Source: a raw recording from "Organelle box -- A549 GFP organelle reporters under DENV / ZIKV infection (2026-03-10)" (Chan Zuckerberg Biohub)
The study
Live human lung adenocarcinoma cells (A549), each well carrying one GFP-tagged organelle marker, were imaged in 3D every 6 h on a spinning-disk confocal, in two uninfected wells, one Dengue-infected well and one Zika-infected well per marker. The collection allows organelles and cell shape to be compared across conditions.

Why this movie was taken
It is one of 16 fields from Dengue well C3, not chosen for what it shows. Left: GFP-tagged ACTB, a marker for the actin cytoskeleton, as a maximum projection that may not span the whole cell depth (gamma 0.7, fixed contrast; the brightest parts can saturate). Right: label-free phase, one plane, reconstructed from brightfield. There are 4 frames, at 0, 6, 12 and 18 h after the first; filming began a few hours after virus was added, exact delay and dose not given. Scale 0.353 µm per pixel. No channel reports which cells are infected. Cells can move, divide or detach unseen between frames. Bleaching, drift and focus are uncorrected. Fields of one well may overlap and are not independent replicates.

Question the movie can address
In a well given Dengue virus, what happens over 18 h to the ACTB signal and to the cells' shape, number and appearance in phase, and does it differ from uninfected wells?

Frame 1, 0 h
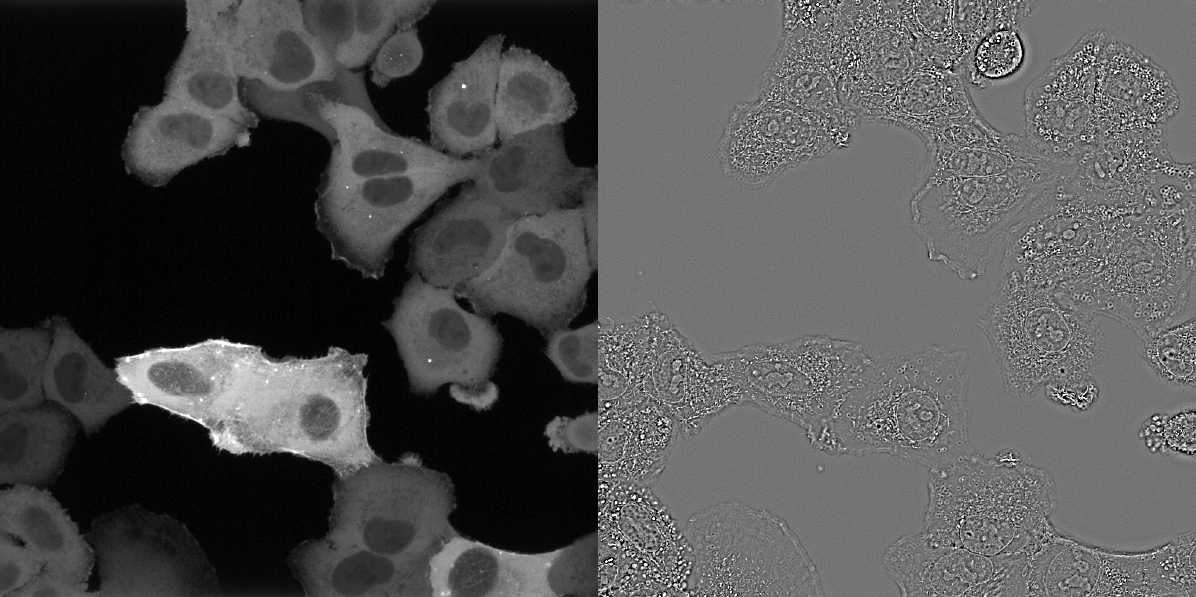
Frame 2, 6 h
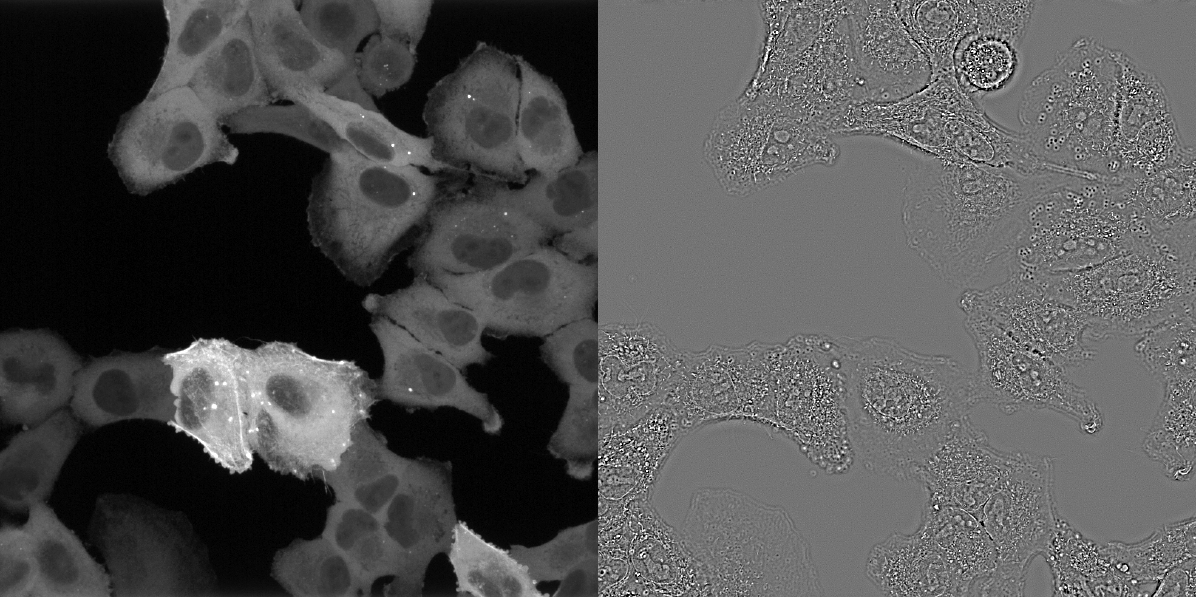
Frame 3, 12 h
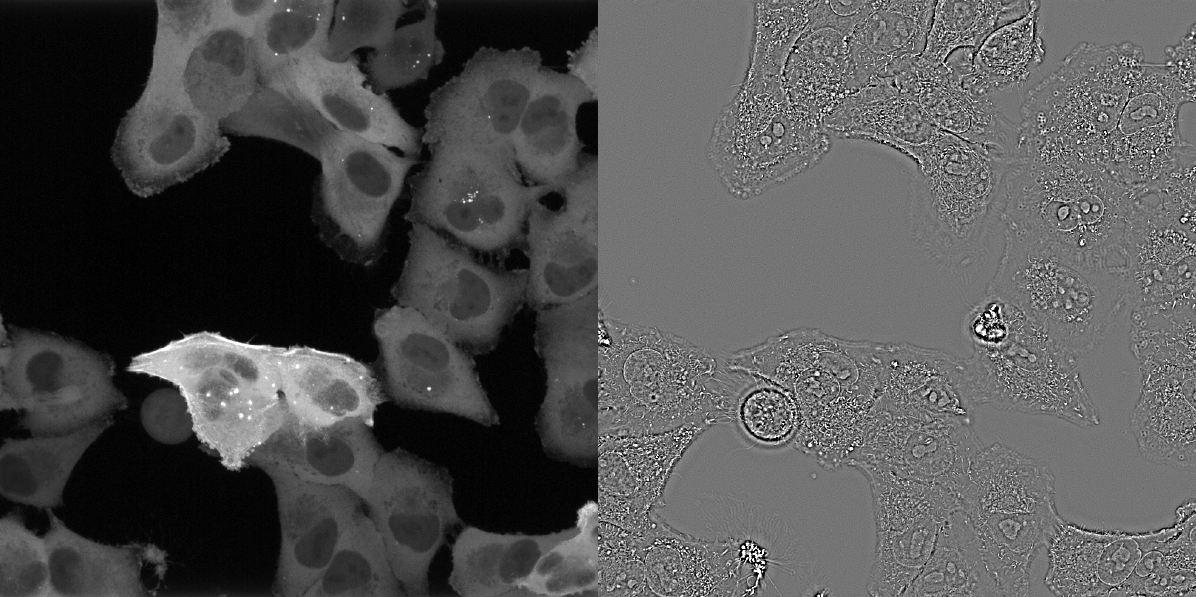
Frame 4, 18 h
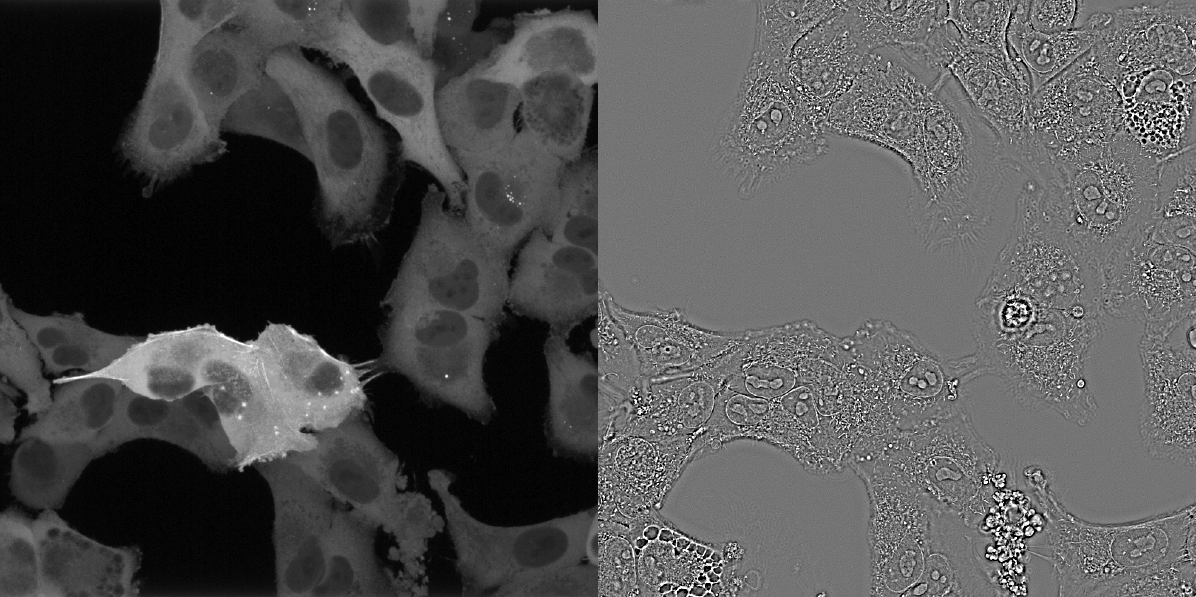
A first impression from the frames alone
Two distant cells fill with large crowded vacuoles within one 6 h interval while staying spread. Seen: both cells lack crowded vacuoles in phase at 12 h and hold many at 18 h. ACTB is excluded from the vacuoles as round holes, and both cells remain attached. Earlier notes record another such cell in one other field of this well and none in three uninfected fields at this time. Inference: onset in separate cells with normal neighbours suggests a cell-autonomous state, such as infection stage, rather than a medium effect. Dilated ER, swollen endolysosomes and macropinosomes all fit. Infection is unmarked and the cells are few.

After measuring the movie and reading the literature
Some cells in Dengue well suddenly fill with vacuoles
In one well given Dengue virus, three still-attached lung cancer cells in three fields went from no crowding to being packed with round bubbles within one six-hour gap; related virus infections are known to do this, but nothing in the film shows that these cells were infected or that the virus was the cause.

What cannot be tested comes first: no channel marks infection, these movies mark no ER or endolysosome, and all Dengue fields share one well. Cause and mechanism are therefore open.

The observation holds. At 12 h two well-separated cells have ordinary granular cytoplasm; at 18 h both are packed with round voids with bright rims in phase, while nuclei stay visible and the cells stay spread. Void cores in each cell's box go 2, 3, 2, 13 and 8, 3, 1, 24 over the four frames. Cores are about 2 µm, up to 3.7 µm; in the upper-right cell they became numerous rather than larger. Actin-GFP holes are plain in the lower-left cell and only mottled in the upper-right one. The measured GFP ratio is no deeper at 18 h than for earlier voids and has no random control, so exclusion rests on the pictures.

Could the processing produce it? Phase is one reconstructed plane and could hide vacuoles lying elsewhere at 12 h; the GFP maximum projection can fill holes in and could hide small ones. So the exact onset is less secure than the 18 h state. A global focus or contrast change is unlikely: fine phase contrast at 18 h lies within its earlier range, and neighbours look unaltered.

It repeats in 1 of 5 other movies: one cell in DENV_8, same interval. DENV_3, one Zika field and two uninfected fields have no crowded cell. That makes 3 cells in 2 of 3 Dengue fields against 0 of 3 others, a split chance gives 1 time in 5, or 2 in 5 without the movie that prompted the question. Against the viral reading, void totals overlap between conditions, the Zika field lacks crowded cells, an uninfected field shows isolated vacuoles, and the detector's score for two true cells (6) barely exceeds an uninfected background spot (5).

A virus-associated cause remains the leading reading at about 45%, because flaviviruses remodel the ER: Zika makes ER-derived vacuoles and Dengue enlarges the ER by 12 h in another human line. Non-viral macropinosome or endolysosome swelling and sporadic or well-specific stress together are more likely than not to match it. 'Normal neighbours' argues against a uniform medium effect, but uninfected cells also vary individually, and the lower-left cell borders debris.

No paper accompanies the record (searches 17, 26). The nearest opened is the Zika review PMC6971992; for Dengue, vacuolized glioblastoma cells. What is left as new is only the live onset within 6 h in three A549 cells. Blind scoring of all 62 ACTB fields, with dsRNA or NS3 staining and ER and LAMP1 markers, would decide it.

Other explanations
1) Macropinosome or endolysosome swelling unrelated to infection (about 28%). For: isolated GFP-excluding round voids occur in uninfected cells near ruffles (UNINF2_12 at 0 h); A549 carry mutant KRAS and can vacuolate in methuosis (PMC9267113, abstract only); the lower-left cell sits against cell debris and may have taken some up. Against: no crowded cell seen in the two control fields; the debris argument does not cover the other two cells. 2) Sporadic stress, light damage or pre-death vacuolation, or a difference peculiar to this well (about 25%). For: one well, last frame only, dying cells nearby. Against: cells stay spread with visible nuclei; the controls, filmed alike, lack it. 3) Focus or phase-reconstruction artefact (about 2%). Against: matching holes in GFP in the lower-left and DENV_8 cells, and neighbours in the same frame that look unaltered. 4) Lipid droplets: less likely because contents are dark in phase, opposite to nucleoli, but the sign of single-plane contrast depends on focus (inference).

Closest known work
Nearest opened: PMC6971992 (passages read), review: time-lapse and electron microscopy showed extensive ER-derived vacuoles in ZIKV-infected cells leading to paraptosis-like death. Same: extensive cytoplasmic vacuoles. Differs: Zika, known infection, origin determined. Its primary source, PMC5470047 (Monel 2017), was tried and is not in the open collection, so whether it compared Dengue or A549 was not checked. PMC10476378 (passages read): vacuolized DENV3-infected U251 cells by electron microscopy, read there as apoptosis; nearest for Dengue itself, other cell, fixed. PMC3366941 (passages read): DENV-2 enlarges the ER at 12 h, visible in DIC, in 2fTGH cells, absent in mock; enlargement, not crowded round vacuoles. PMC7508361 (passages read): ZIKV vacuolates human myoblasts, 48 h. PMC8121593 (passages read): DENV exposure vacuolates blood monocytes (82.53% vs 24.06% at 24 h), linked to TNF. PMC9640912 (passages read): live DENV imaging in U2OS, ER signal rises over 20 h. PMC3847886 (passages read): more MDC-positive vacuoles in DENV-2 HepG2. PMC9267113 (abstract only): drug-induced vacuolation of A549, no virus. Left as new: only the live view of onset within 6 h in 3 A549 cells of a Dengue-exposed well, infection unproven.

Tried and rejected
A phase-only blob detector also flagged dead blebbed remains and missed crowding in the third cell: its single DENV_8 cluster and its Zika cluster were debris. Requiring a GFP dip, the densest 18 h spots were the two reported cells (13 and 6 voids within 40 px) and the DENV_8 cell (6); uninfected1_10 reached 5, which on inspection is granular cytoplasm beside nuclei. So the detector does not separate the two weaker true cells from background and those calls rest on the eye. Field void totals at 18 h overlap: Dengue 32, 19, 13; uninfected 18, 10; Zika 26, so no population shift is shown; Zika also rose, 4 to 28 by 12 h. A second small DENV_8 cell (lower right, 18 h) is dark-textured with gaps but ambiguous and was not counted. Scoring was not blind. The first two frames of uninfected1_10 were scanned by detector and one crop, not viewed whole. Thirteen of 16 Dengue fields, 29 of 31 uninfected and 14 of 15 Zika fields were not opened. The first reader's count of three uninfected fields was not checked; I viewed two.

